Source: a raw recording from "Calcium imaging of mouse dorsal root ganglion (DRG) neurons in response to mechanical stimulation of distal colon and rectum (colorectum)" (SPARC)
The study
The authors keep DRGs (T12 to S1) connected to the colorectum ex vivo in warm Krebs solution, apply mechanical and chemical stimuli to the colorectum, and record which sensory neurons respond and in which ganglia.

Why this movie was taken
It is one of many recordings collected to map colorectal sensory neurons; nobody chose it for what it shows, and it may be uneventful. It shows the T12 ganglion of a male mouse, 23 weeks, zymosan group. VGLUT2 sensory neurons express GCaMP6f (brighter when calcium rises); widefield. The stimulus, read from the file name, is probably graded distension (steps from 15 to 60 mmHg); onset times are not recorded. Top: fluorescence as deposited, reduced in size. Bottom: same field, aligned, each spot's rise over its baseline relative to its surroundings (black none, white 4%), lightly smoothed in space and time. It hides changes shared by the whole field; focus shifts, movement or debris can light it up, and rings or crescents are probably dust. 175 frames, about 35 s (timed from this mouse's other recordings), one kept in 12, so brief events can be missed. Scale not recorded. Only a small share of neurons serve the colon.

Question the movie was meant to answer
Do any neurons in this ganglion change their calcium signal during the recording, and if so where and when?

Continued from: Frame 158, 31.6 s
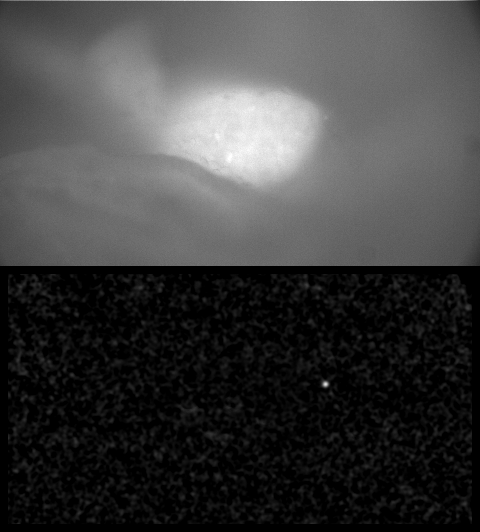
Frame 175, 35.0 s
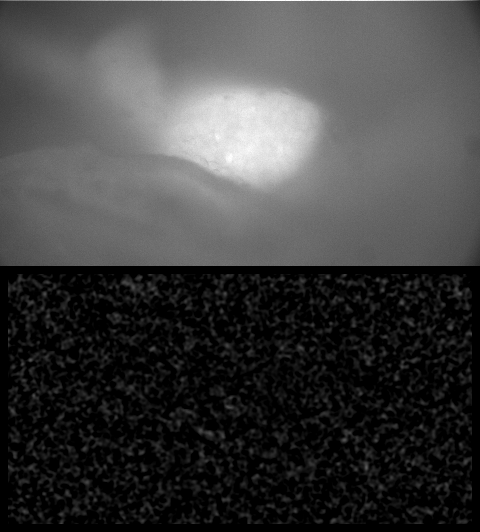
The small structure beyond the ganglion's far end ends its latest flare quickly, then stays silent until recording stops. It is bright at 31.6 s, a faint trace at 32.2 s and gone by about 33 s, also from the raw image. GCaMP6f can fade this fast, especially in a thin process where pumps clear a small volume, but the previous fade took about 2 s. A calcium source would need firing that stopped abruptly now and tapered then; an attached fragment tilting in and out of focus gives such variable timing just as easily.

Faint lines along the lower-margin cell borders and a small ring at one of the dust positions come and go. No soma fills with signal.

Over the recording, the lower-margin neuron's early two-peaked signal is a probable calcium transient, and the outlying structure's repeated flares remain ambiguous. The neuron's signal peaked before the first tissue displacement and the structure's flares do not keep time with the displacements, so neither looks driven by distension. If the four growing displacements mark the pressure steps, the T12 somata in view gave no visible response to any of them, although weak or brief ones could have been missed.

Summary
T12 sensory neurons carry signals from the body to the spinal cord. When distension makes a colonic ending fire, spikes reaching the soma open calcium channels and GCaMP6f brightens, then fades as calcium is cleared. Most of this ganglion stayed at rest. One neuron at its lower margin, touching the brightest cell, began with a raised signal (0.0 s), peaked near 1.2 s and again near 3.2 s, fell below half by 4.6 s and was close to baseline by 8 to 9 s. The tissue was displaced four times, at about 7.8–10.7, 14.1–17.3, 19.3–23.7 and 25.7–30.4 s, each time further than before, and sprang back each time. These are probably the four distension steps pulling on the nerve. No soma visibly responded to them. A small structure just beyond the ganglion's far end flared in one place at about 12.5–13.9, 16.1–18.3, 24.7–27.0, 27.4–30.4 and 31.0–32.2 s, then stayed silent. It could be a thin process or small neuron firing intermittently, or an attached fragment.

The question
Yes, probably one neuron. The soma at the lower margin is raised from 0.0 s, has two peaks and is near baseline by 8 to 9 s, while the bright cell touching it stays steady. When the tissue later sits in the same position (11.1 s) the neuron stays dark, so movement is a poor explanation. Its signal peaked before any displacement, so it is unlikely to be a distension response. The structure beyond the far end changes repeatedly (faint at 13.1 s, strong at 26.4 s, absent at 35.0 s), but its identity is unproven. The caps at 21.9 and 26.4 s occur on and off the ganglion, so they are fixed dust. No other soma changes convincingly during any of the four probable steps. A soma-sized rise of about 3% lasting a second should have been visible; weaker or briefer responses, or cells out of focus, could have been missed.

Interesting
1. The tissue movement probably records the stimulus. The four displacements grow, end about 6.5 s apart, and the last two last about 4.6 and 4.9 s, like the 15, 30, 45 and 60 mmHg steps of 5 s used in a similar preparation (PMC6513768). A second distension recording of this ganglion shows the same sequence within about 2 s, and two recordings with flow along the lining do not. Confidence is moderate to high. A pressure trace recorded with the images would test it. If it is right, the silence here means that these T12 somata do not visibly report even the strongest step.

2. The lower-margin neuron's two peaks and slow recovery suggest bursts of firing without distension. It might be ongoing activity in an afferent from the colon or from another target. Confidence in calcium is moderate to high; the cause is a guess. Longer baselines, tracing from the colon, and comparison with mice not given zymosan would show whether it is a colonic neuron and whether inflammation matters.

3. The outlying structure is about a third as wide as a soma, rises within a few tenths of a second and fades over one to two seconds without blurring. It moves with the tissue, and flares both when displaced and at rest, and also in a recording without distension. It might be a process with ongoing activity, or a fragment turning in the bath. Confidence is low. A confocal stack and a calcium-insensitive marker would separate these; tetrodotoxin should stop spike-driven flares.

